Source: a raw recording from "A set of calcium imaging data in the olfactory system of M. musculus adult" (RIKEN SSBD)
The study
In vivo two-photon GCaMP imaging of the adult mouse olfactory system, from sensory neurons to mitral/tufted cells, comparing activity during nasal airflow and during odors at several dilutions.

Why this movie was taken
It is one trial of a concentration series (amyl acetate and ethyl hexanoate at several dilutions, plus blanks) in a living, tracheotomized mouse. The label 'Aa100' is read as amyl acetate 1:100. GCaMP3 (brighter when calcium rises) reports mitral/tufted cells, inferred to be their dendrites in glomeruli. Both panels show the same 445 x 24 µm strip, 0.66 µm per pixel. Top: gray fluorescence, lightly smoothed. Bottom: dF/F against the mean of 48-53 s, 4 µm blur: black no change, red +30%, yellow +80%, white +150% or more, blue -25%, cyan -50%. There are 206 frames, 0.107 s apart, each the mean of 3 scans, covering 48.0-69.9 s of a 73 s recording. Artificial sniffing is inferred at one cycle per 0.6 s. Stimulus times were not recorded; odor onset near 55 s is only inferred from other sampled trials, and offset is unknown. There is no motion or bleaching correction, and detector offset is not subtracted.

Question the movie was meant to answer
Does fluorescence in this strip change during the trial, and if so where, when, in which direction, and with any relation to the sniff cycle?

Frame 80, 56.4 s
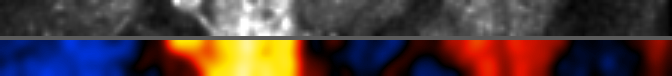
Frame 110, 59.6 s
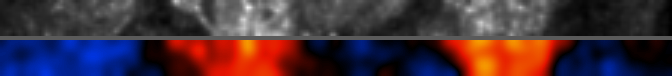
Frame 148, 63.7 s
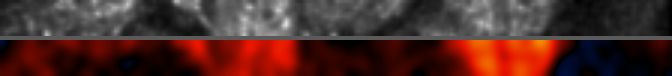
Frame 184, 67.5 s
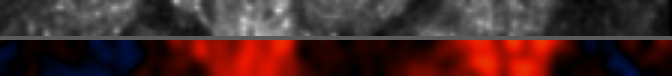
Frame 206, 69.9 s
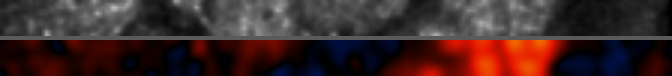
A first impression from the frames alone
Larger, tonic second response just after the probable odor offset. Seen: sniff-paced peaks of about 55% with clear troughs give way at about 61 s to a broad maximum of about 73% at 61.6-62.3 s, then a fall to about 37% by 63.7 s. The two maxima still lie close to the earlier 0.6 s grid, so sniff input may continue while the troughs fill in. Established: slow calcium clearance cannot create a new rise. Inference: release from lateral or presynaptic inhibition, an off-response, or lingering odorant that drives the receptors continuously. The leftmost glomerulus recovers at the same moment, which favours a shared circuit switch. The notes report a decline at this point in a 1:2700 trial, so the effect may depend on concentration.

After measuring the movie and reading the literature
Glomerulus brightens again after odor probably ends
In three of four odor trials, one cluster of odor-processing nerve endings in a mouse brain became more active for a second or two just after the odor probably stopped; why it did so was not tested.

The cause could not be tested. There is no odor sensor trace, no sensory-input imaging, no drug and no repeat trial. What can be counted is this: in 3 of 4 odor trials from one mouse, one glomerulus rises again just after the odor probably ends, and in 2 of 4 it passes every one-sniff mean during the odor.

In the main movie (amyl acetate 1:100) the mean over one sniff climbs from 0.78 to 1.18. With ethyl hexanoate it climbs from 1.16 to 1.50 at 1:300 and from 0.69 to 0.93 at 1:900. At amyl acetate 1:2700 it falls, and in the blank it rises only 0.10. Changes of this size do not occur by chance in the baseline, where the largest is 0.08. The expected trough near 61.2 s is missing, but the second phase is not fully tonic: two sniff-spaced maxima remain. Sniffing continues elsewhere in the strip. Motion, saturation, repeated frames, spillover, display scaling and three-scan averaging do not explain it. The offset time is inferred from the blank, where a far-right region switches off after about 61.1 s.

My best explanation, about 45%, is that a brake on this glomerulus lifts before its excitatory drive has faded. In favour, strong amyl acetate drives it less than weak, and only the strong dose gives the rise. Several measurements speak against it. Ethyl hexanoate drives it more at the higher dose, yet both doses give the rise. The odor-suppressed middle region and this glomerulus change within about one frame of each other in only 1 of 3 trials. The left region, cited by the first reader as sharing the switch, is also suppressed and recovers in the blank. Loss of sniff pacing happens at 1:2700 with no rise, so the two events are separable. I therefore drop the idea of a shared circuit switch.

A surge of odor as the valve closes remains possible (about 20%): with ethyl hexanoate 1:300 the left region rises at the same moment. It fits the main movie poorly, since suppressed regions recover there rather than deepen.

The nearest paper I opened reports both on and off responses in 28 of 500 measurements of mitral/tufted glomeruli, and weaker output at higher dose is also known. What is left as new is a sniff-resolved example, present at 1:100 and absent at 1:2700 in single trials. The source paper could not be found and may plot these traces.

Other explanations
1. Odor surge or lingering plume at valve closure, about 20%. For: in Ehx300 the left region also rises (0.84 to 1.18) at the same time, 62.2 s. Against: in Aa100 the second glomerulus rises only 0.06 and the suppressed left and middle regions recover rather than deepen; in Ehx900 the left region falls. Not excluded without a PID.

2. Residual odorant falling through the best dose of a non-monotonic glomerulus, about 15%. For: amyl acetate 1:2700 drives it more than 1:100. Against: ethyl hexanoate is monotonic over its two doses, yet shows the rise.

3. True off-response or rebound of mitral cells, about 10%. Against: the glomerulus was excited just before, and shows nothing after Aa2700.

4. Valve or airflow change, under 5% as sole cause; the blank rise (+0.10) shows that it may add a little.

5. Motion, focus, saturation, repeated frames, spillover, under 2%.

6. Change of sniff rhythm, about 2%: period stays near 0.60 s in well-paced regions.

Remainder unknown.

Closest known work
Nearest: PMC8474650 (passages opened; Storace and Cohen 2021). Two-photon imaging of mouse mitral/tufted glomeruli: 28 of 500 measurements had both an on and an off response, not seen in sensory input. Same: on plus off in one output glomerulus. Left as new: only the details here, namely artificial sniffs resolved one by one, and presence at amyl acetate 1:100 but not 1:2700, in single trials.

PMC11908152 (passages opened): nearly half of mitral/tufted glomeruli rise then fall with dose. Same: smaller response at the higher dose for one odor. Different: no off rebound in the passages read.

PMC3578271 (passages opened): offset-locked juxtaglomerular cells, isoamyl acetate among odors. Different cells.

PMC4219419 (passages opened): mitral cells occasionally show off-responses.

PMC6397952 (abstract and passages): some mitral/tufted cells respond to concentration decreases; spikes, single cells.

PMC8059884 (passages opened): calcium suppression nearly always goes with reduced glutamate input, so a brake may be presynaptic or sensory.

PMC3610170 (passages opened): offset responses in awake mice can come from sniff bursts; sniffing here is inferred to be artificial and keeps its period.

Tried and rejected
Rejected as causes: motion (under 0.2 native pixel), repeated frames, saturation (0 in this ROI in the main movie), spillover, display gamma (rise present at exponents 1.0, 1.25 and 1.6; in Ehx900 it stays at or just below the odor maximum), choice of pixels (all 9 sub-strips of the glomerulus and its edges rise in Aa100).

Averaging: each frame is the mean of 3 scans, 5.6 frames per sniff, and this sampling resolved clear troughs before 61 s, so it did not erase them or make a rise in one-sniff means. The movie is a time excerpt of the recording, cut into a 24 µm strip of one plane; the excerpt cannot make the rise, but it hides what the rest of the glomerulus does.

Withdrawn from my first version: loss of pacing as a mark of the rebound (Aa2700 loses it too); a network-wide switch; 'within about 2 sd' for the blank (it is +0.10, sd 0.027).

Not testable: cause, odor time course, repeats.

